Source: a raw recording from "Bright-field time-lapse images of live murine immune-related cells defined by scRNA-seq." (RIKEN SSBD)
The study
The depositors filmed single live mouse cells in bright field, then isolated each with an automated cell picker and profiled it by single-cell RNA sequencing, which gave its type. One set covers three cell lines (T cell, leukemia, hematopoietic progenitor); the other covers primary blood CD4+ T, CD8+ T and B cells.

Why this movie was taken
It is one of many recordings in a collection linking label-free images to sequencing-defined cell types, and was not chosen for any event. It shows one cell typed as hematopoietic progenitor line; the three lines appear to have been imaged as a mixture (inferred from the file name). Greyscale transmitted light, Nikon Ti2-E, 20x objective, one focal plane. Brightness is optical contrast and depends on focus; there is no reporter. 30 frames, 1 min apart, 0 to 29 min. The field is 32 x 32 µm, enlarged 4x to 0.08 µm per pixel, with fixed contrast and no frames dropped or averaged. The crop appears to be re-centred on the cell in each frame (inferred), so travel cannot be read. No treatment, stimulus or control is recorded; medium, temperature and substrate are unknown.

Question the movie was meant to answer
What do the outline, size and internal texture of this cell look like in bright field, and do they change over 29 min?

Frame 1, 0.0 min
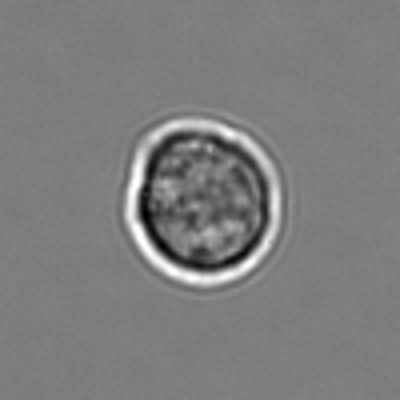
This is a single mouse blood progenitor, a suspension cell whose shape is set by a contractile actin-myosin cortex under the plasma membrane, pressing against the pressure of the cytoplasm. In haematopoietic progenitor lines generally, a large nucleus fills much of the cell, leaving a fairly thin cytoplasm with mitochondria, vesicles and abundant ribosomes. These cells grow without firm attachment, and local weakening of the cortex or fresh actin assembly can push out blebs or broad protrusions within a minute or so. One-minute sampling can therefore follow slower remodelling but may miss a whole bleb cycle. The recording asks how stable this cell's outline, size and texture are over half an hour, without any stimulus on record.

At the start the cell is rounded and about 10-11 µm across, with a continuous, sharply refractile edge, which suggests an intact membrane. Its cortex is not uniformly tense: a broad, low bulge rises on one side, bounded by shallow indentations, probably a small protrusion or an old bleb. The interior is mottled, consistent with organelles and chromatin seen through the whole thickness, but no nuclear border can be assigned confidently. I see no cleavage furrow and no fragmentation that would suggest apoptosis.

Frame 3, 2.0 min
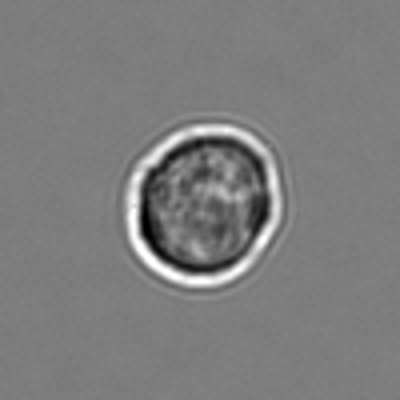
The progenitor turns a little in its own plane, carrying its uneven outline with it, while its cortex sharpens and then relaxes one small point. The broad bulge present at the start is still there at 1 and 2 min, but shifted the same way each time, by roughly 15-30 degrees and then about 15 degrees. A low shoulder on the neighbouring flank stands out as a short, blunt point at 1 min, then relaxes by 2 min into a wide shoulder ending at a notch. The corner on the opposite side also seems to have been carried round rather than newly raised, although a dark pocket now lies beneath it.

The zones under the point and that corner look darker and smoother than the mottled interior, so they may hold cytoplasm poor in organelles. That would fit small blebs, in which pressure pushes fluid out where the cortex yields; known blebs expand in 10-30 s and retract over 1-2 min (PMC4632591). Actin-driven ruffles could look similar at this sampling. The cell keeps its overall size. Its mottling matches the earlier pattern only weakly by 2 min, so organelle movement, tilting or a focus shift adds to the turn.

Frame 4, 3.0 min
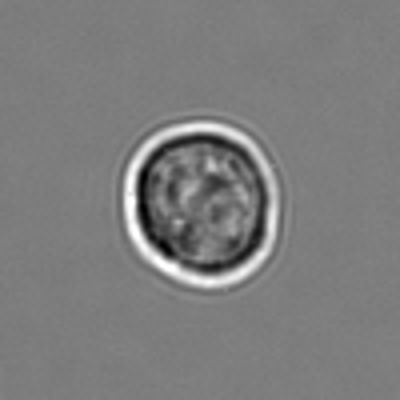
The progenitor has probably rolled in its own plane by about 60 degrees within this minute, carrying its uneven outline to a new position, rather than taking back its protrusions. Turned by that angle, both its internal pattern and its outline at 2 min fit those at 3 min far better than they do unturned. The old notch would then lie near the small step that now indents the edge further round the shouldered side, so the step may be the same notch, smoothed. Such a large turn suggests a cell held weakly, if at all, by its substrate.

The cortex also relaxes somewhat, since the outline is slightly less oval and the dark, smooth zone under the former corner is no longer distinct. That could be organelle-poor cytoplasm mixing back into the cell, or some tumbling out of the plane. The mottling is coarser, so single organelles cannot be followed, and focus may contribute. Projected size is within a few percent and the edge stays continuous, consistent with an intact cell.

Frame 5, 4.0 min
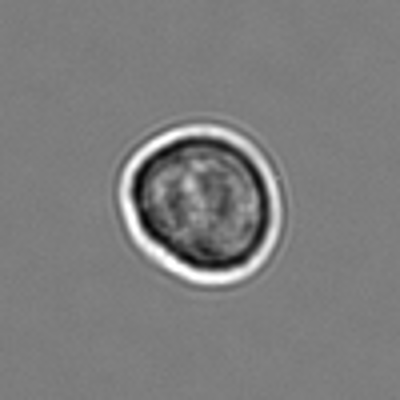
The progenitor has turned a further 20 degrees or so the same way and become more asymmetric, with a broad, blunt bulge standing out beside a long, flattened, slightly hollow flank. The turn accounts for part of the new profile: rotated by that angle, the earlier outline already shows a shoulder and a flat stretch in these places. The cortex has deformed as well, because the hollow is deeper and the cell is a little longer on one axis and shorter on the other. Such a pattern would arise if the cortex tightened along the flattened flank and yielded next to it, though actin assembly pushing the bulge forward, or some tilting that brings another profile into view, could look the same.

Mottled contents reach close to the base of the bulge, so, unlike the earlier smooth zones, it looks less like a freshly inflated, organelle-poor bleb. Projected size changes by only a few percent, which fits shape change without obvious swelling. The edge remains continuous.

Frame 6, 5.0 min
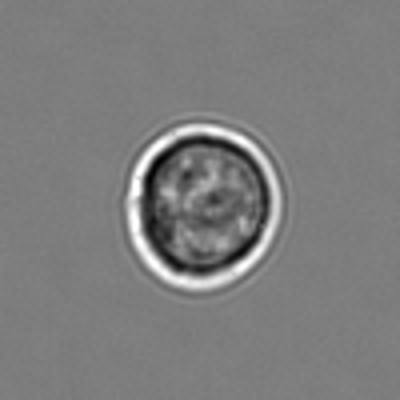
The progenitor has rolled back by about 60 degrees in its own plane, so its broad bulge has been carried round more than withdrawn. The internal pattern and the whole outline fit this turn: the bulge, the hollow flank and the bulge on the far side all reappear about 60 degrees further round. The roll runs opposite to the previous two, so the cell is rocking back and forth rather than spinning steadily. Passive motion of a loosely held cell would do this, though movement of its own surface could contribute.

The cortex also evens out, since the carried hollow is only about half as deep and the cell is less oval. Cytoplasm probably flows back toward the hollow flank as tension becomes more uniform.

A dark, fairly smooth patch under the cortex probably is the dark patch that lay deep inside the rim a minute ago, moved by the same roll, rather than freshly displaced cytoplasm. A tiny faint nub marks the rim near the carried hollow, possibly a small membrane projection. Projected size is little changed, and the central dark spot cannot be identified as a nucleolus.

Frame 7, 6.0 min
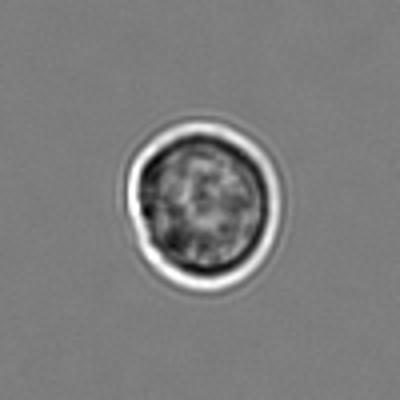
The progenitor has probably turned again and deepened the hollow in its flank, with a low, broad bulge standing next to it. The outline of a minute ago, turned by about 25 degrees, largely fits the new one, so the hollow near the tiny nub may have been carried round rather than newly formed. It has deepened, however, from about 0.3 to 0.55 µm below the mean radius, and ends at a small step. Contraction in that stretch, pushing cytoplasm toward a neighbouring yielding zone, would fit the deepening.

The internal pattern no longer matches at any angle of in-plane turning. The cell has therefore probably tumbled partly out of the plane or rearranged its contents, and either could also alter the profile. The nub is no longer distinct, and whether it seeded the bulge is a guess.

A dark, fairly smooth pocket lies beneath the bulge, resembling the zones under the earliest protrusions and perhaps holding organelle-poor cytoplasm. Another dark patch lies deeper inside the hollow flank and cannot be traced to the earlier one. Projected size is about the same and the edge is continuous.

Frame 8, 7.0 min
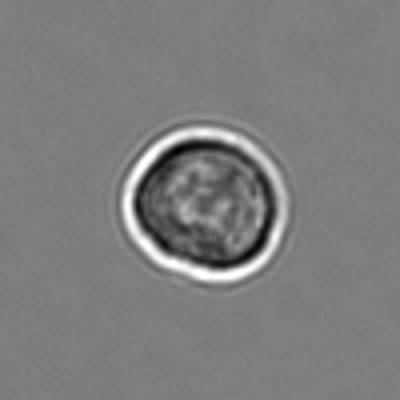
The progenitor has rolled in its own plane by about 45 degrees, carrying its bulge and the neighbouring hollow round the cell together. Turned by that angle, the internal pattern and the outline of a minute ago both match closely. The hollow that lay on the flank is now the shallow indentation further round the underside, and the low bulge beside it is now the broad lobe. The change in long axis follows from the same turn, because the cell is about as oval as before. The cortex itself has therefore changed little in this minute, and the asymmetry has lasted at least two frames.

This weakens a reading of rapid bulging here and fits a loosely held cell that rocks on its substrate or in the medium. What turns it is not visible.

The dark pocket under the bulge has given way to an evenly grey, finely textured zone, with the coarser mottling lying deeper. That suits cytoplasm with few large organelles, perhaps now mixing with the rest, although a slight tilt or focus could soften the contrast. The edge remains continuous and projected size is little changed.

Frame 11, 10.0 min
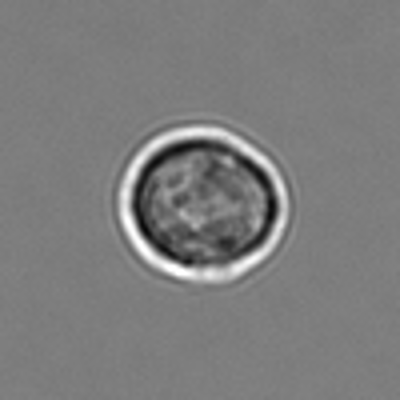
The progenitor turns a further 20 degrees by 8 min, then holds nearly the same orientation through 10 min, which lets real changes in its cortex be seen. The turn brings the earlier indentation to the underside, where it becomes shallower, and a blunt corner stands out on one flank beside a straightened stretch. The cell withdraws that corner by 9 min, then by 10 min elongates again from about 11.4 to 11.7 µm, flattening the same stretch and the flank below. Because the internal pattern barely turns between 8 and 10 min, this rounding and elongation is mostly true deformation. The straightened site may yield repeatedly under cortical contraction.

Along the underside, the refractile edge becomes faint and uneven at 8 min and stays so through 10 min, with granular contents or a dark patch just inside. With so little turning, this is probably one disturbed patch of surface lasting at least two minutes. Small ruffles or blebs tilted out of focus could do this. A membrane tear is less likely, since the cell keeps its size and contrast.

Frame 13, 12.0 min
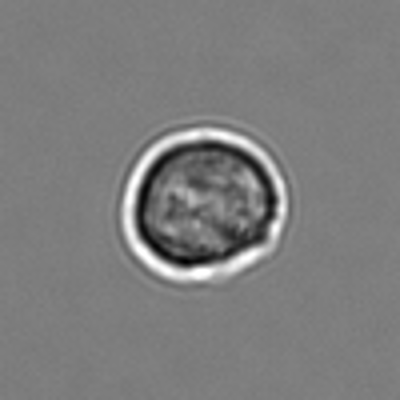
The progenitor stays elongated but rolls by about 20 degrees by 11 min, then probably swings back by about 45 degrees by 12 min, when a small, sharp corner appears low on one flank. The first roll carries the whole oval outline with it, and the faint underside rim becomes sharp again along the way. That recovery weakens the case for a membrane tear. The opposite lower flank is drawn in at 11 min, with a beaded inner edge.

By 12 min a flat to slightly hollow stretch lies across the underside and ends at the new corner. The outline fits the drawn-in flank having been carried round to this place by the larger roll, so the disturbed zone need not have jumped from one side to the other. The internal pattern matches too weakly in this second minute to confirm the roll or to exclude tilting.

Above the corner the rim is thin and scalloped, with dark granular material just inside. Local cortical contraction could pucker the membrane this way beside a small bleb, or actin could be raising a ruffle. Projected size changes by only a few percent.

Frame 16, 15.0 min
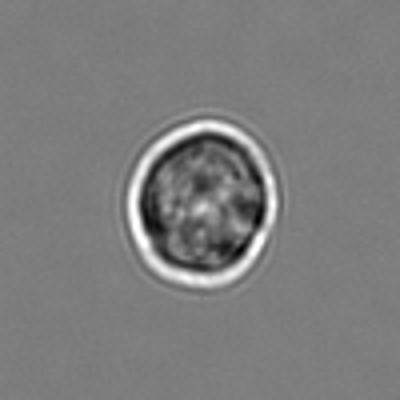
The progenitor shows surface activity at new sites each minute, then rolls in its own plane by about 40 degrees while changing its profile. By 13 min it has withdrawn the sharp corner, while a small step appears on the far upper flank and a blunt shoulder on the near side. Both have largely smoothed by 14 min, when a short shelf juts from the underside. The dark inner band is interrupted and paler there, as expected if cytoplasm has pushed out a small bleb where the cortex yielded. The internal pattern is too changed between 12 and 14 min to say whether tumbling helped.

By 15 min a broad, rounded lobe occupies the underside between two shallow flank indentations, and the long axis has swung by about 70 degrees. Rolling accounts for much of that swing and deformation or tilting for the rest. The roll would have carried the shelf beyond the underside to the next flank, where no shelf now stands. The small bleb has therefore probably been drawn back, and the lobe is more likely a separate stretch of cortex. The indentations are shallow and off-centre, so they do not make a case for a cleavage furrow. Projected size falls by less than 4% and the rim is continuous, so this still looks like reversible reshaping of an intact cell.

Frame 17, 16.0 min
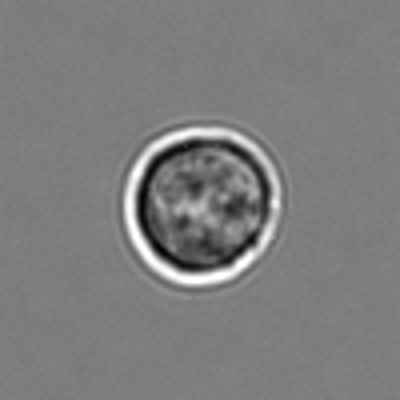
The progenitor has pulled in its underside lobe and rounded up within a minute, probably as cortical tension evened out and cytoplasm flowed back into the cell body. It has shortened along the lobe's axis by about 4% and widened across it by about 7%, so projected size rises slightly, within its usual scatter. The flank indentation on one side has filled out, further weakening any case for a cleavage furrow.

Two dark patches and the paler area between them keep almost the same arrangement and angle across this minute. Rolling in the plane is therefore negligible here, so this rounding is mostly true deformation and the lobe it removed was probably real too.

Rounding is incomplete: the other flank still holds a small, sharper step near its old indentation, beside a thinner rim with a bright bead. This may be a small membrane fold or bleb left as the lobe retracted. The dark inner band is thicker and more even, which fits a rounder edge, though focus could contribute.

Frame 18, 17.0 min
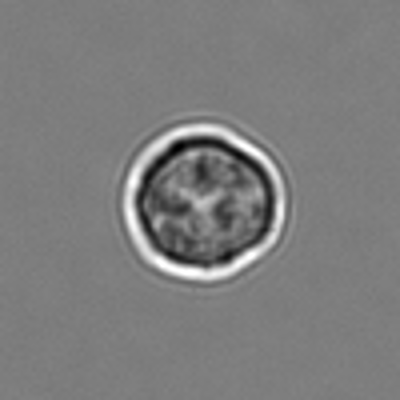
The progenitor has rolled by about 30 degrees in its own plane, carrying its outline and contents round together, and has bulged only modestly on top of that. The three dark patches around a pale centre persist and are displaced the same way, and the small step has moved with them to become part of a flat, slightly hollow stretch on the lower side. Turned by the same angle, most of the earlier outline fits the present one.

The cortex has deformed too. A new flattened stretch has formed above, so that a broad, low lobe stands between two drawn-in zones and the cell is slightly less round than a minute ago. Contraction on either side of a yielding zone would do this, though actin assembly could also push the lobe out. The patches have changed shape somewhat, so a small tilt remains possible.

The bright bead is gone, with only a faint nub further round, perhaps its remnant carried by the roll. Projected size is little changed and the rim is continuous.

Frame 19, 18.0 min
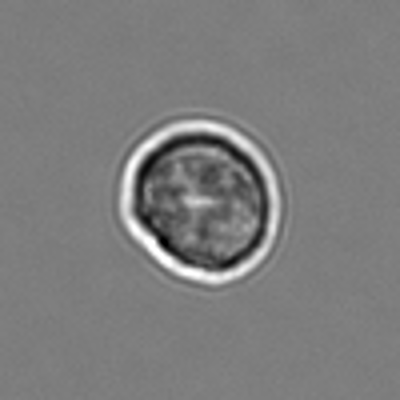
The progenitor rolls a further 30 degrees or so the same way and, on top of that, draws in a new stretch of cortex on its lower flank. The dark patches around the pale centre, now bar-shaped, are displaced together by this angle. The roll would not carry either earlier hollow to the new site, so the cortex has probably deformed anew. Both stretches that bordered the lobe are now convex, while a long flank across the underside has become flat to slightly hollow, between a blunt shoulder and a rounded lower bulge.

The cell has also become more oval, with almost the same projected size. Local contraction along the hollow flank, with cytoplasm displaced toward the shoulder and bulge, would fit, although some tilting could expose a different profile.

Fine, layered lines lie just inside the rim near the lower bulge, perhaps a membrane fold. The edge is continuous.

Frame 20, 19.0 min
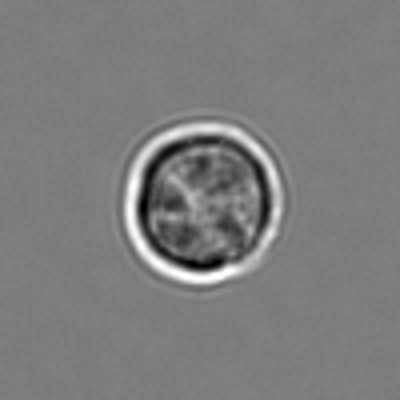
The progenitor has filled out its hollow flank and rounded up within a minute, while a new short stretch of cortex on the opposite side of the underside has become disturbed. Refilling with almost no change in projected size fits cytoplasm flowing back as local contraction relaxes.

At the new site the refractile rim is thin and blurred between a small corner and a shallow notch, and the dark inner band is broken, with granular contents close beneath. As at 8-10 min, a small ruffle or bleb tilted out of focus is likelier than a tear, because size and contrast hold elsewhere.

The dark patches have probably turned back by about 25 degrees, because their arrangement fits that of 17 min at nearly the same angle. The backward turn could also have carried the fold-like lines seen at 18 min toward the disturbed site. It would have moved the hollow rather than erased it, so real deformation accompanies it. The central pale bar is gone, however, and tilting or focus remains possible.

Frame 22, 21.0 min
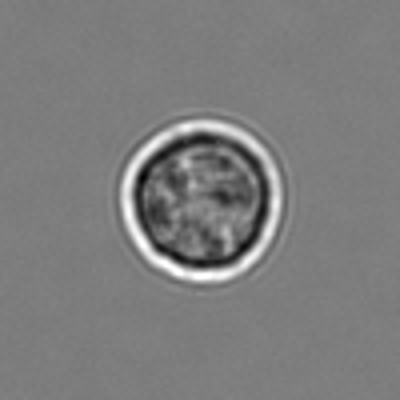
The progenitor first restores its disturbed surface, then appears to roll in the plane by roughly an eighth of a turn. At 20 min the blurred underside patch has resolved into a sharper rim beside a shallow notch, with a smooth, dark pocket where the inner band is interrupted. This fits a small bleb or fold being drawn back by the cortex, and further weakens the case for a tear. The pale spoke and the dark patch beside it barely move during that minute, so this change is probably local.

By 21 min several dark patches and pale streaks seem displaced the same way around the cell, and the notch on the lower flank fits the same turn, so it may be the old one carried along. Some earlier jumps of surface activity may likewise have been rolling. The inner band has also closed and the cell is rounder, so retraction probably continued. Projected size is little changed. What drives the roll is unknown.

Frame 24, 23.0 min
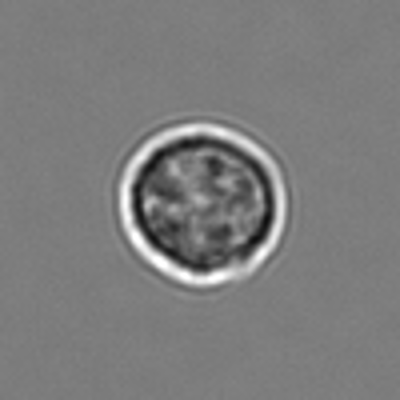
The progenitor pushes a rounded lobe from its underside within a minute, then largely draws it back, leaving a disturbed stretch of cortex on the lobe's other side. At 22 min the existing notch has sharpened at one edge of the lobe and the flank at the other edge has straightened. A smooth grey zone fills the lobe, probably cytoplasm with few large organelles. A dark patch and a pale streak deeper in the cell barely move, so the lobe is probably true deformation, with the cortex yielding between two tighter zones, rather than another roll.

By 23 min the notch has filled into a nearly straight flank. Across the underside, the rim is faint at a small step and the dark inner band is kinked, with dark contents just beneath. A small fold or bleb out of focus fits, as at 19 min, when the rim recovered. The mottling is too rearranged to exclude tumbling in this second minute. Projected size is little changed.

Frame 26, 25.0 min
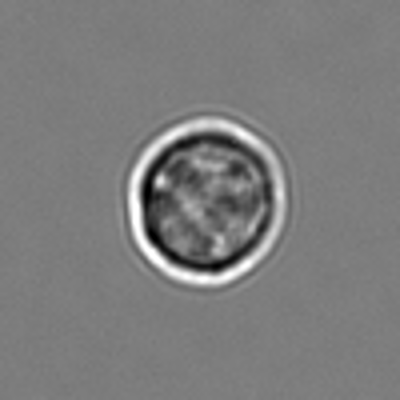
The progenitor restores the disturbed underside cortex by 24 min while a new small step appears higher on the neighbouring flank, beside a straightened stretch with a thin rim. The dark patches turn by only some 10-15 degrees in that minute, far less than the distance between the two sites, so a roll did not carry the disturbance. One small fold or bleb was more likely drawn in as the cortex yielded elsewhere. Recovery of this rim again weakens the case for a tear.

By 25 min the new step has smoothed out and the cell has lengthened slightly on one axis, from about 11.1 to 11.4 µm, without narrowing across it, while a shallow hollow lies above the former step. The same dark patches and a pale spot near the rim seem displaced together by roughly 35 degrees, in the reverse direction. This suggests an in-plane roll, with slight cortical deformation on top. A thin pale arc inside the rim may be the fold carried round, but tilting or focus could reveal it too. Projected size rises by under 3%.

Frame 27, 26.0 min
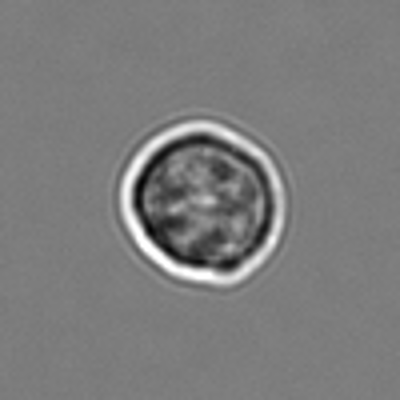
The progenitor has shortened its long axis and raised a small bleb-like corner on the underside, so deformation continues on top of another partial roll. The corner sits beside a shallow step, where the dark inner band breaks and a smooth, dark pocket fills the tip. This fits a little organelle-poor cytoplasm pushing out where the cortex yielded, though a membrane fold or actin-driven ruffle remains possible. A slight kink in the inner band lay nearby at 25 min, so this site may already have been weakening.

The upper dark patch, the pale arc inside the rim and the pale spot near the underside seem displaced slightly the same way around the cell, suggesting a small in-plane roll. Rolling alone would not create the new corner, flatten two opposite flanks or widen the cell. The bright spot near the other rim is dimmer and possibly deeper, so tilting or focus may contribute. Projected size is little changed and the edge remains continuous.

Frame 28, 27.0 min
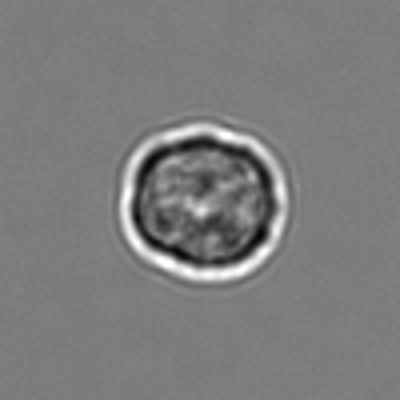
The progenitor no longer shows its bleb-like corner and now puckers its cortex at several sites at once, rather than bulging at one. The underside has rounded out and its dark inner band has closed, which fits cytoplasm being drawn back from the corner as the cortex recovers. Meanwhile a blunt peak has risen at the top between two shallow hollows, a small notch indents the right flank, and the lower left flank is slightly hollow. Several short contracting stretches with yielding zones between them would give this scalloped outline, though small actin-driven ruffles could too.

The internal pattern cannot be matched convincingly to that of a minute ago at any angle, and the pale arc is gone. The cell has therefore probably tumbled or rearranged its contents, so some of these undulations may be a different part of the surface brought into profile. A bright central spot is now distinct, but it cannot be traced back. The cell is slightly more oval with little change in projected size, and its edge remains continuous, so these shallow, scattered dents do not suggest division or fragmentation.

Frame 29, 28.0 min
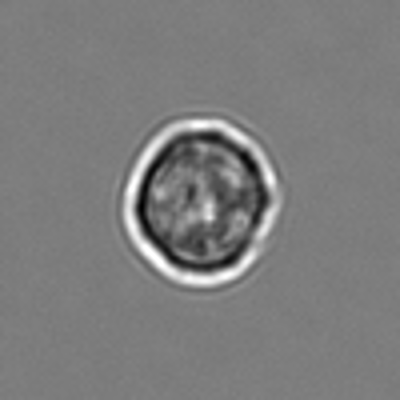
The progenitor has rolled in its own plane by roughly 50-55 degrees while its scalloped outline smooths and a blunt corner forms on the right flank. The internal pattern around the central bright spot matches that of a minute ago closely once turned by this angle. The long axis has swung by nearly a right angle, so the roll explains over half of it and uneven cortical tension, or a slight tilt, probably the rest.

The roll would have carried the small pucker seen at 27 min to the upper right. The corner therefore more likely arises from cortex that faced the lower right than from that pucker sharpening. The rim is thin and faint at its tip, and below it the cortex is straightened, with a gap in the dark inner band and a small break in the bright rim. A small bleb or membrane fold tilted out of focus fits; similar faint stretches recovered earlier, so a tear is less likely.

The top is now a low, broad cap and the lower left flank is fuller. The earlier peaks and hollows do not all reappear at the turned positions, so the cortex has deformed as well. Projected size falls by about 6%, still within the range of the recording.

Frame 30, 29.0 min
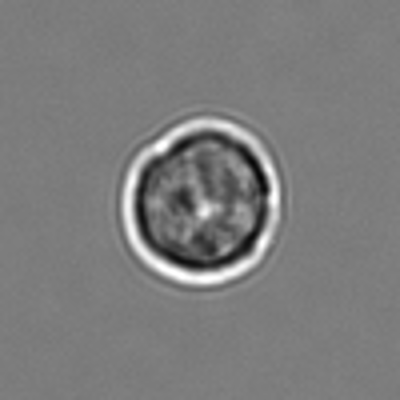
The progenitor has drawn in the blunt corner on its right flank and, within the same minute, puckered its cortex on the opposite upper left flank. The right side is now rounder and its broken rim is continuous again, further weakening the case for a tear. A bright bead and a gap in the dark inner band remain near the old tip, perhaps a leftover fold, and a small shoulder persists lower down. The new notch, bright at its base, separates a domed top from the left flank, as expected if the cortex contracted locally there, though an overlapping fold could look similar. It is one-sided, so it does not suggest a cleavage furrow.

The central pale spot and the dark patches to its left and below keep their arrangement and turn together by only about 15-20 degrees. That roll does not reproduce the new outline, so local deformation is the main change in this minute. Over 29 min, the cell's outline and texture changed repeatedly, partly because it rocked back and forth in its own plane and partly through small, reversible deformations of its surface. Its projected size stayed nearly constant, without visible division or fragmentation.

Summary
This mouse blood progenitor behaves as an intact, loosely held cell that rocks back and forth in its own plane while its surface deforms slightly and reversibly. In such cells generally, a contractile actin-myosin cortex holds in pressurised cytoplasm. Where the cortex tightens the edge draws in, and where it yields cytoplasm pushes out. That mechanism is inferred here, since neither actin nor myosin is labelled.

Much of the apparent reshaping is the same uneven outline carried round by rolling. Internal patches and outline turned together by about 60° one way at 2-3 min, 60° back at 4-5 min, 45° at 6-7 min and 20° at 10-11 min. Further rolls came at 14-15, 16-18, 20-21 and 27-28 min. Other changes occurred with little turning and are true deformation: the cell elongated at 10 min, withdrew an underside lobe from 15 to 16 min and raised another at 22 min. It also filled out a hollow flank at 19 min despite a probable small backward roll. At 5-6, 12-14 and 26-27 min the interior could not be matched, so the cell may have tumbled. By 29 min one notch remained on the upper left flank. Projected size stayed nearly constant, and faint stretches of rim recovered, so lasting membrane damage is unlikely.

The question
The movie answers this partly. The outline is clear: a near-round cell about 11 µm across (10.1-11.8 µm on its short and long axes), with a refractile edge whose bulges, notches and corners mostly depart from a circle by 0.6 µm or less. Frames at 0, 4, 16, 21 and 29 min show this range, including the asymmetric state at 4 min and the nearly circular one at 21 min. Projected area stays between about 90 and 98 µm² with no evident trend, although volume cannot be measured from one plane. The interior is mottled throughout. Much of the change in its pattern is in-plane turning; organelle movement, tilting and focus cannot be separated in the rest, and no nuclear border is certain. One cell cannot show which features distinguish progenitors.

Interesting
1. Some protrusions do rise or retract within a minute without a roll, and several overlie smooth, dark zones. They may be blebs filled with organelle-poor cytoplasm; in known blebs, expansion takes 10-30 s and retraction 1-2 min (PMC4632591). I am fairly sure of the deformation at 10, 16, 19 and 22 min, but less sure of blebbing over actin ruffling. Filming every few seconds with membrane and F-actin markers, then inhibiting myosin or Arp2/3 separately, would test this.

2. The rim repeatedly becomes faint and then recovers (8-11, 19-20, 23-24 and 28-29 min). These stretches probably mark small folds or blebs tilted out of focus, with moderate confidence; brief membrane wounds that reseal are less likely. Z-stacks of a membrane marker with a membrane-impermeant dye in the medium would distinguish them.

3. The cell turns by typically about 20° and up to about 60° per minute, in both directions. Confidence is high where interior and outline agree; the brighter side of the rim stays fixed, so the picture itself is not rotating. By estimate, a free sphere this size in water would turn about 20° per minute by thermal motion alone, so much of the rocking may be passive. The larger turns may need medium flow or surface activity. Three-dimensional tracking of nucleus and mitochondria, with and without gentle immobilisation or cytoskeletal inhibitors, and with passive beads alongside, would help.

